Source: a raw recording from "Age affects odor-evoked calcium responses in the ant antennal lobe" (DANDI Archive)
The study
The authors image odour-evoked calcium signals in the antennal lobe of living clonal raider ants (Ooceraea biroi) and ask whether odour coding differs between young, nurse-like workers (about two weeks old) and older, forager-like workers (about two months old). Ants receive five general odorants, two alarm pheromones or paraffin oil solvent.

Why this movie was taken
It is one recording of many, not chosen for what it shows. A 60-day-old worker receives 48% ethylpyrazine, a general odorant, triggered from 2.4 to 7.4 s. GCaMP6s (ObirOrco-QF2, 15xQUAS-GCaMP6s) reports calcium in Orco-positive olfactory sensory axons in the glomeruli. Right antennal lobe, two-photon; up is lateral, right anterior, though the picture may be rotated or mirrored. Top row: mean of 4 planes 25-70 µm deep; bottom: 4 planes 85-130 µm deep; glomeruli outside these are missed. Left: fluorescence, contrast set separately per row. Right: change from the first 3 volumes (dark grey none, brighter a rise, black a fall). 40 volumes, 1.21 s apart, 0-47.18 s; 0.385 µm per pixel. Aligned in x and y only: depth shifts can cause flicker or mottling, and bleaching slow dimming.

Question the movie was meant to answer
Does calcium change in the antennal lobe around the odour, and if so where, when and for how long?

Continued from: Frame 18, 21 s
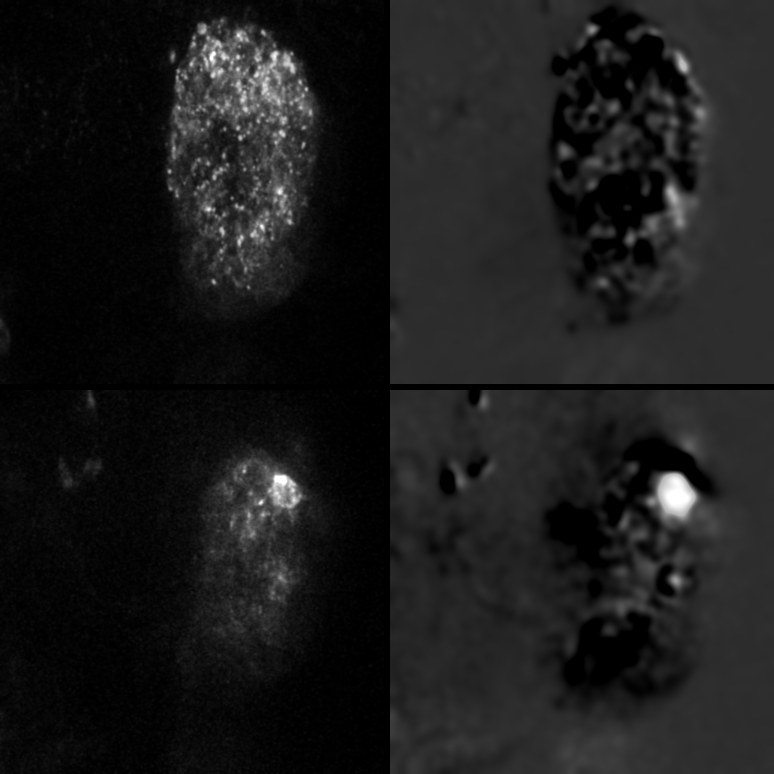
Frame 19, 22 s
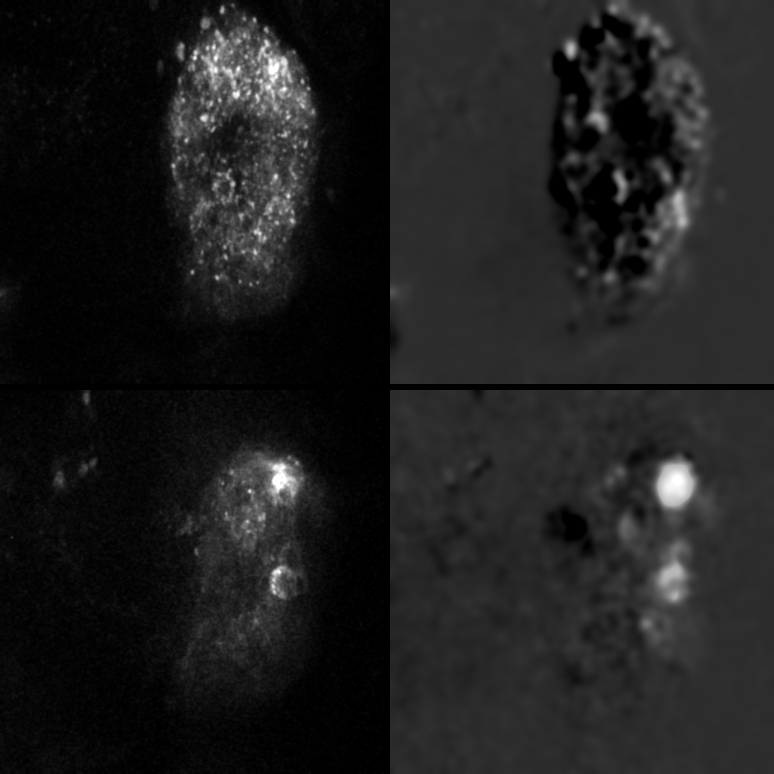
The receptor neurons of both anterior deep glomeruli still hold raised calcium about 14 s after the trigger ends, and the second glomerulus's loss at 21 s was indeed displacement. Within one volume its axons again form a nearly complete rim, brightest posteriorly, with a clear rise, and the broad deep falls mostly vanish. The cluster beyond the posterior edge returns only dimly and still shows a compact fall, so the deep lobe is not quite at its baseline depth. The strongest glomerulus is a compact clump again, with no obvious decline.

Just medial to the second, the weak rise reappears after a third shift. This favours a faint third input, although the same brain position could also recreate the same offset from baseline.

Superficial axons, unlike at 16 and 19 s, keep their broad falls. Their puncta are replaced, a small ring appears as at 1 s, and the lateral end extends outward, so movement remains likelier than inhibition. The brain may have tilted or deformed, or moved between the scanning of shallow and deep planes.

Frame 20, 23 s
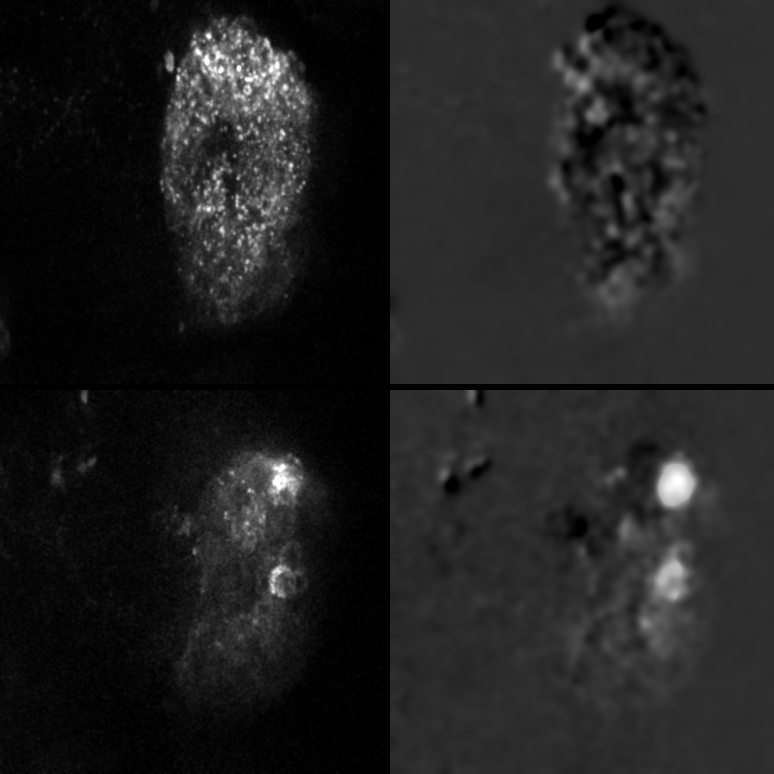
The receptor neurons of both anterior deep glomeruli still hold raised calcium almost 16 s after the trigger ends, while the superficial lobe now springs back as well. Its broad falls collapse within one volume into finely mixed rises and falls, its lateral end draws in and its medial end extends, confirming that displacement, not inhibition, caused the 22 s pattern. Superficial axons recovered one volume after the deep ones, which fits a brain returning partway through the 22 s scan if shallow planes are recorded first, though tilt or deformation remains possible.

The strongest glomerulus stays a bright clump with no clear decline, and the second keeps its rim, still brightest posteriorly. Medial to the second, the weak rise spreads into a diffuse patch without a rim. Its persistence slightly favours weak input, but its spread could equally be residual displacement: the cluster beyond the posterior edge shows paired rises and falls, so the deep tissue is not exactly at baseline.

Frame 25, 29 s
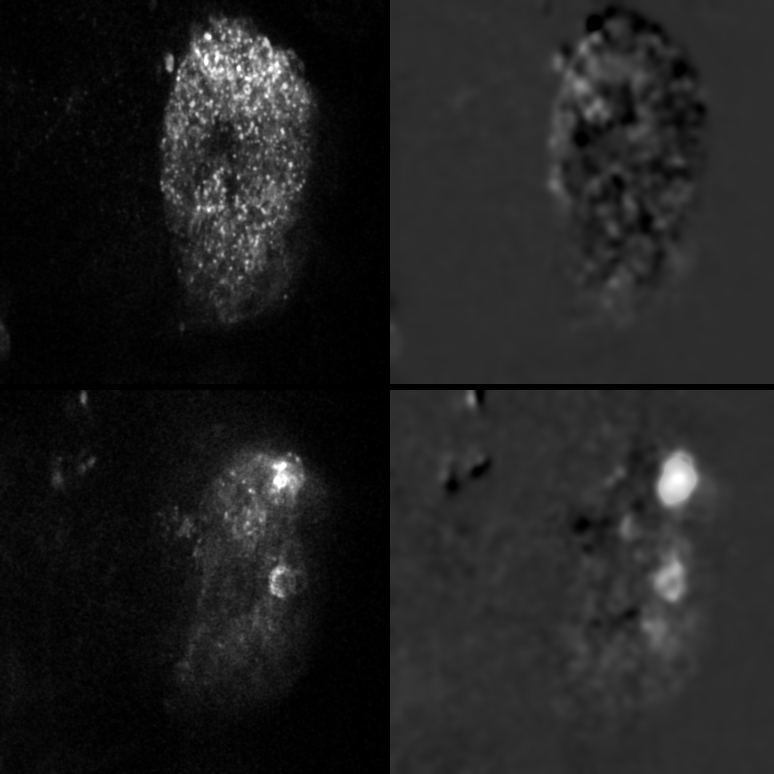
The receptor neurons of both anterior deep glomeruli still hold raised calcium almost 22 s after the trigger ends, and a quieter brain now makes their time courses easier to compare. From 23 to 29 s no lurch interrupts the recording: the cluster beyond the posterior edge stays in view, with only a small constant offset, and superficial axons keep a similar mottled pattern that drifts slightly by 28-29 s.

The strongest glomerulus shows no clear decline, although its brightest pixels may be near the display limit. The second dims slightly and its rise becomes more ring-like, mostly by 25 s, then holds; this could be slow calcium decay or a small change of section. Such a plateau outlasts typical GCaMP6s decay, so lingering odour or continued firing remains likelier.

Medial to the second, the weak rise contracts to a small patch that persists throughout. This favours faint input over haze, but a fixed offset from the mixed baseline could still produce it.

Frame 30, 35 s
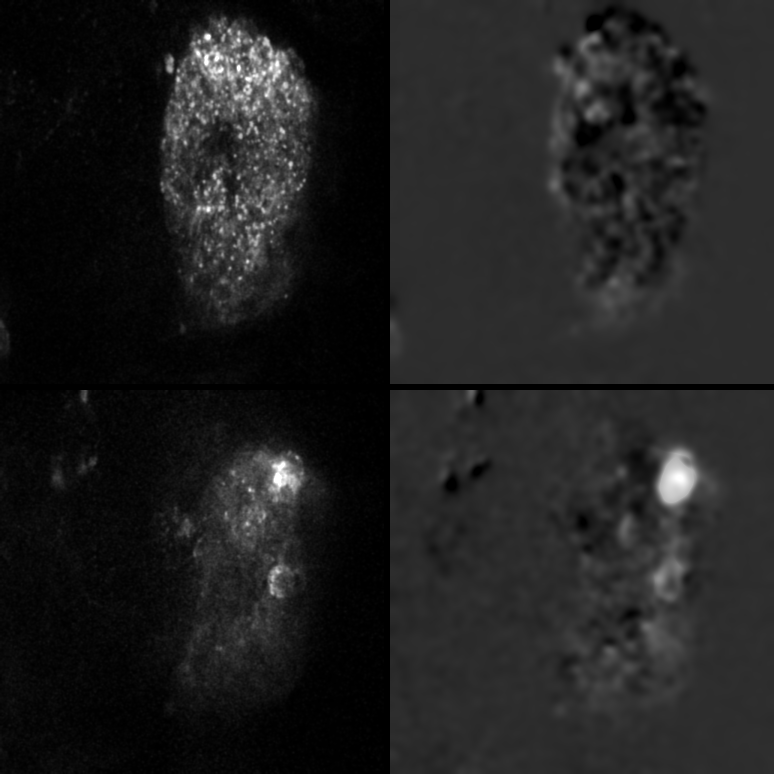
The receptor neurons of the second, weaker glomerulus may be losing calcium almost 28 s after the trigger ends, while those of the strongest one largely hold theirs. The second glomerulus holds its rise near 65% above baseline until about 31 s, drops to about 50% within the single volume at 33 s, then stays nearly level while its ring looks thinner at 35 s. Superficial axons shift briefly at 33 s and largely recover by 34 s, and the pattern of terminals inside the second glomerulus also differs slightly at 33 and 35 s. A step that then stops fits a small change of section at least as well as decay, so both probably contribute.

The strongest glomerulus dips only slightly below its level at 24-27 s and gains a small notch at its lateral edge that probably reflects section. If lingering vapour is thinning out, the less sensitive receptor type would be expected to lose its drive first, but these volumes do not yet establish that.

The possible third input, medial to the second, fades into diffuse haze by 34-35 s. That fits a weak response ending, but residual displacement remains possible.

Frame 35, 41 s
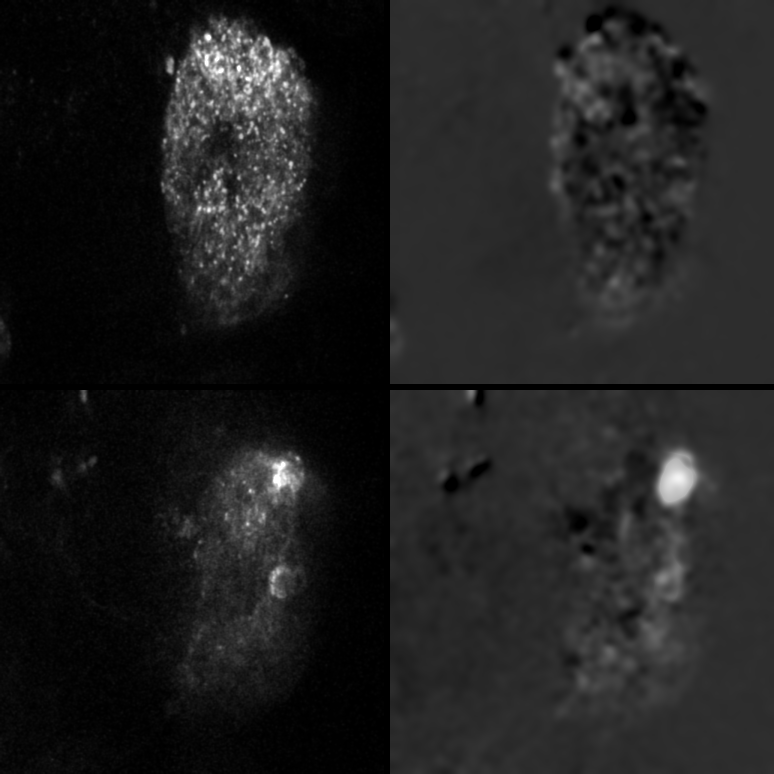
The receptor neurons of the second glomerulus are losing calcium slowly, and those of the strongest one may be starting to, almost 34 s after the trigger ends. With its section once more like that before 33 s, the second glomerulus regains a rise of about 55% above baseline at 36-38 s. That recovery shows that part of the 33-35 s dip was a change of section, yet it stays below the 65% or so held until 31 s, so some decay is real. By 41 s its anterior rim is dimmer and the rise has fallen to about 40% and become patchier.

At 39 s the brain shifts briefly. The medial end of the superficial lobe and the deep medial neuropil show paired rises and falls, and the second glomerulus seems to show a brighter arc; all of this largely reverses by 40 s, so it is not renewed input.

The strongest glomerulus keeps its bright clump, but its rise at 41 s sits somewhat below its plateau at 24-27 s, while the neuropil around it has not dimmed. Its offset remains unmeasured.

Medial to the second, a diffuse rise remains without a distinct glomerulus. Since it shifts with the surrounding mottling, residual displacement now seems likelier there than a third input.

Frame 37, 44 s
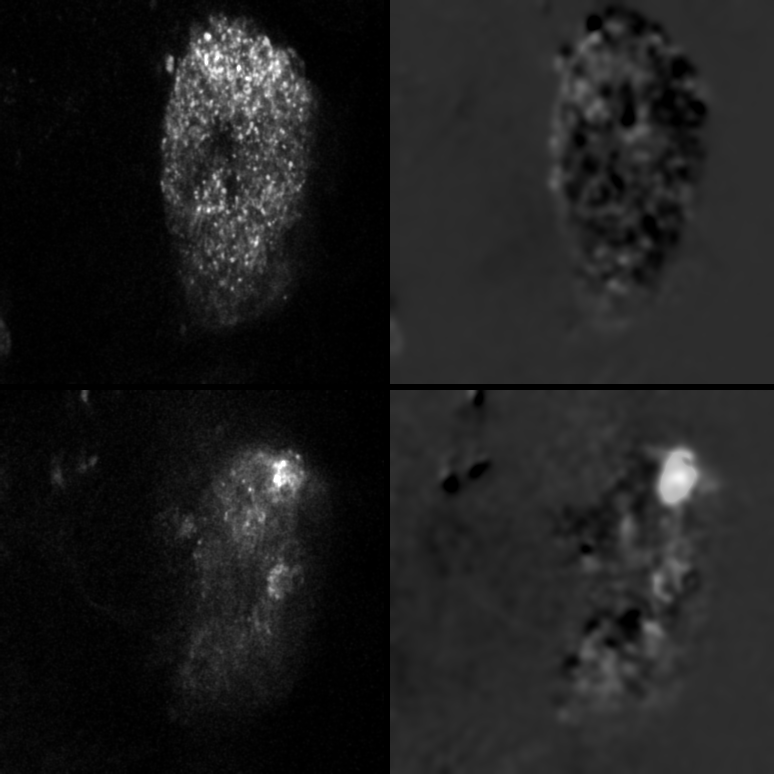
The receptor neurons of the strongest anterolateral glomerulus still hold raised calcium about 36 s after the trigger ends, a little below their earlier plateau, while the medial part of the lobe probably moves. Little changes by 42 s. At 44 s the second glomerulus abruptly loses its clear ring and becomes a patchy clump of terminals, its reduced rise now beside a fall at the anterior margin. Fine streaks of axons appear just medial to it, and rises and falls sharpen together across the medial neuropil. Such paired changes within one volume fit a new optical section better than sudden calcium loss or new input.

The strong glomerulus changes only slightly and the cluster beyond the posterior edge barely at all, so the brain may be tilting or deforming rather than shifting as a whole. A steady cluster therefore does not guarantee a steady section through the second glomerulus, so its slow decay remains likely but less secure. The slightly deeper superficial falls also fit movement, perhaps with some bleaching.

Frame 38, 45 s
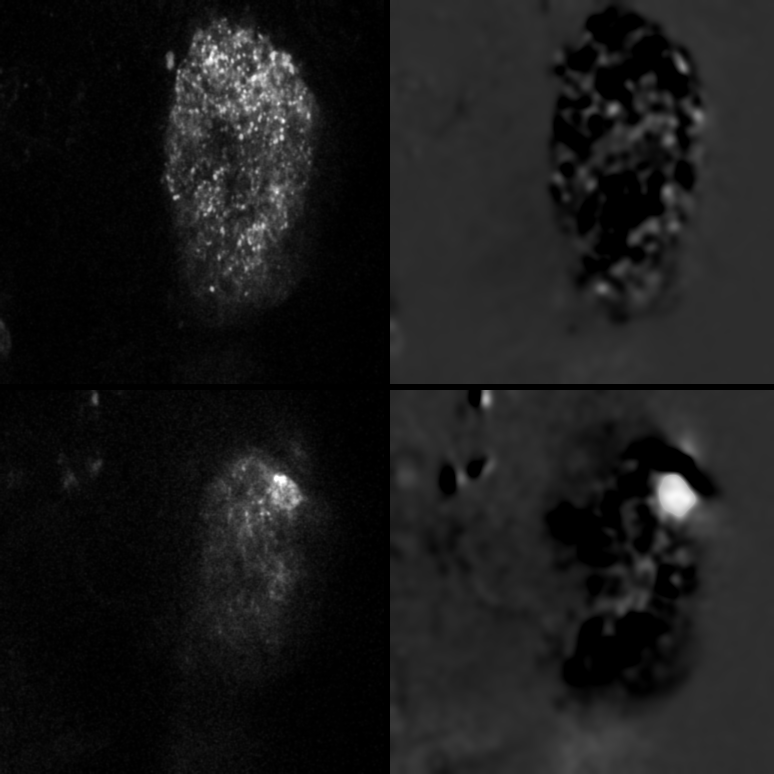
The receptor neurons of the strongest anterolateral glomerulus still hold raised calcium more than 37 s after the trigger ends, through one of the largest displacements of the recording. Its bright terminals move medially within one volume and form a more rounded body with a partial rim, and the rise travels with them. That ties the signal to this glomerulus, although the smaller area of the rise probably reflects section and says little about decay.

The deep lobe's lateral end is drawn inward, leaving a curved fall where its cap lay at baseline. Its medial end retracts too and the cluster beyond the posterior edge disappears, so a smaller section of the lobe is probably in view. The second glomerulus breaks into scattered terminals beside falls; its calcium cannot be judged here. Superficial axons also show broad falls and replaced puncta. All this fits movement, not inhibition, and the medial change at 44 s may have been its beginning.

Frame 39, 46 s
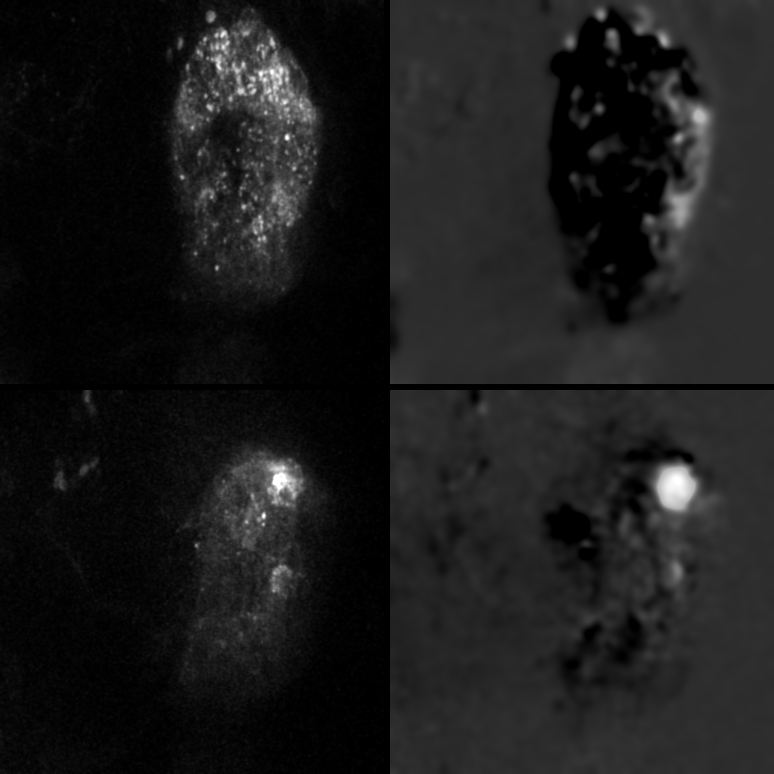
The receptor neurons of both anterior deep glomeruli appear to hold raised calcium more than 38 s after the trigger ends, as the deep lobe springs partly back. Within one volume the curved fall at the lateral cap thins, the medial falls shrink and the fine terminals of the lateral lobe regain much of their usual arrangement, so displacement, not inhibition, caused the 45 s pattern. The strongest glomerulus moves back laterally as a bright clump with its strong rise intact.

The second glomerulus regains a small cap of terminals with a modest rise, so its input had not simply ended at 45 s. The rise is smaller than before 30 s, as slow decay predicts, but the section still differs from baseline: the cluster beyond the posterior edge remains out of view and leaves a compact fall in its place.

Superficial axons are displaced further: falls deepen, rises line the anterior margin and puncta are replaced. As at 22 s, the deep tissue recovers first, which fits tilt, deformation or movement during the scan better than a late superficial response.

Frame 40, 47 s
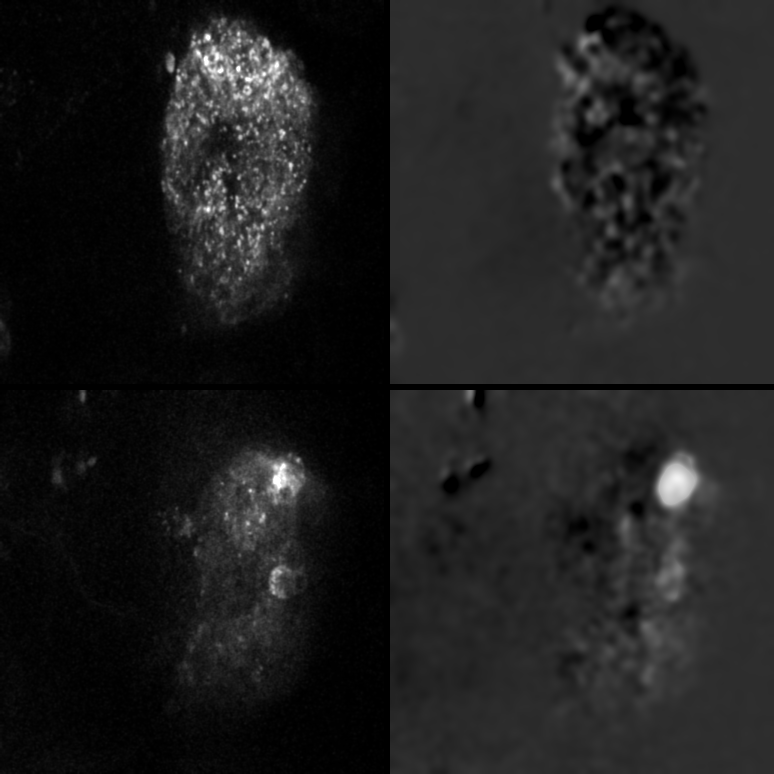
The receptor neurons of both anterior deep glomeruli still hold raised calcium almost 40 s after the trigger ends, as the superficial lobe springs back. Superficial axons exchange broad falls and anterior rises for finely mixed changes within one volume, so the 46 s pattern was displacement, not inhibition or a late response. They recover after the deep axons, as at 23 s.

The second glomerulus regains a nearly complete rim, brightest posteriorly, in a section that closely matches the one at 23 s. Its rise is now under half what it was then, about 37% against 86% above baseline, so its slow calcium decay is more secure than it seemed at 44 s. Dimming at the cluster beyond the posterior edge shows that depth still differs from baseline, but it did so at 23 s too.

The strongest glomerulus has lost only about 15% of its rise over the same interval, so its response outlasts the recording. Overall, ethylpyrazine presentation was followed by one strong, sustained input and one weaker, waning one; a third deep input and any superficial response remain unproven. Lingering vapour or continued firing could sustain them, which this recording cannot separate.

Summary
Odour-activated sensory neurons send spikes to their axon terminals in the antennal lobe. Calcium enters there and drives transmitter release onto local and projection neurons; GCaMP6s reports only this input. Before the trigger, axons showed only mixed rises and falls, best explained by brain movement. Calcium rose faintly in one anterolateral deep glomerulus at about 6 s, was distinct by 7 s and strong by 8 s (about 115% above baseline). It went on climbing after the trigger ended, to nearly 240% at 16 s, held near that level until about 31 s, and was only about 15% lower at 47 s. A second deep glomerulus, further medial along the anterior edge, rose weakly at 8 s, reached nearly 90% at 16 s, and waned to about 37% by the end.

The brain lurched repeatedly, notably at 1, 11, 15, 18, 21 and 45 s, producing broad falls and paired changes that reversed within a volume or two. Those falls are not evidence of inhibition. Superficial axons showed no convincing response.

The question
Partly answered. Calcium rises after the trigger in two restricted deep sites, probably one glomerulus each. The 7-8 s frames show the onset, and the 16 and 19 s frames show both sites near their peak. The strong rise lasts at least 40 s and outlives the recording, so its duration is unknown. The weaker one fell by more than half between 23 and 47 s in closely matched sections, although its dip at 33-35 s was partly a change of section.

A second ethylpyrazine recording from this ant lights the strongest glomerulus at the same place, from about 6 s to the end. The alarm pheromone 4-methyl-3-heptanone, given to the same ant, instead recruits the second glomerulus and leaves the strongest one without a comparable response. Odour identity, not a shared air or valve artefact, therefore best explains the strong response, though no solvent trial was compared. The second glomerulus's response to ethylpyrazine is less certain: the repeat shows only a weak, mottled rise there.

A third deep input and any superficial response remain unproven, because movement contaminates even the three-volume baseline. A faint rise between the two sites and another medial to the second persist from about 12 s but have no clear glomerular outline. Glomeruli outside the imaged planes are missed.

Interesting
1. Calcium in the strongest glomerulus climbs for about 8 s after the trigger and outlasts it by almost 40 s. Lingering vapour, prolonged receptor firing or slow calcium clearance could sustain it, though clearance alone would not give the climb. In flies, some odorants leave one receptor type firing for minutes after a brief pulse while other receptors stop, and pyrazine ligands have been likened to these (PMC4735300). The duration is clear; display saturation in the brightest terminals may hide part of the decay, and the cause is unknown. Measuring vapour at the antenna while recording sensillar spikes, with longer imaging, would separate these.

2. The second glomerulus loses more than half its rise while the strong one keeps about 85%. Its receptor type may be less sensitive and lose drive first as odour thins, or its neurons may adapt faster. Since it also answers an alarm pheromone, ethylpyrazine may be only a weak ligand for it. I am fairly sure of the difference, much less of the cause. A concentration series with motion-corrected volumes would test it.

3. Terminals of the second glomerulus form a rim around a dimmer centre, brightest posteriorly. The partial rim is already visible at rest and simply brightens with odour, so it reflects where the sensory axons lie and not a pattern of activity. Sensory axons may branch mainly near the glomerular surface, leaving the core to other neurites. I am fairly sure of the rim, less of the arrangement. High-resolution staining of sensory axons, projection neurons and synapses would test it.

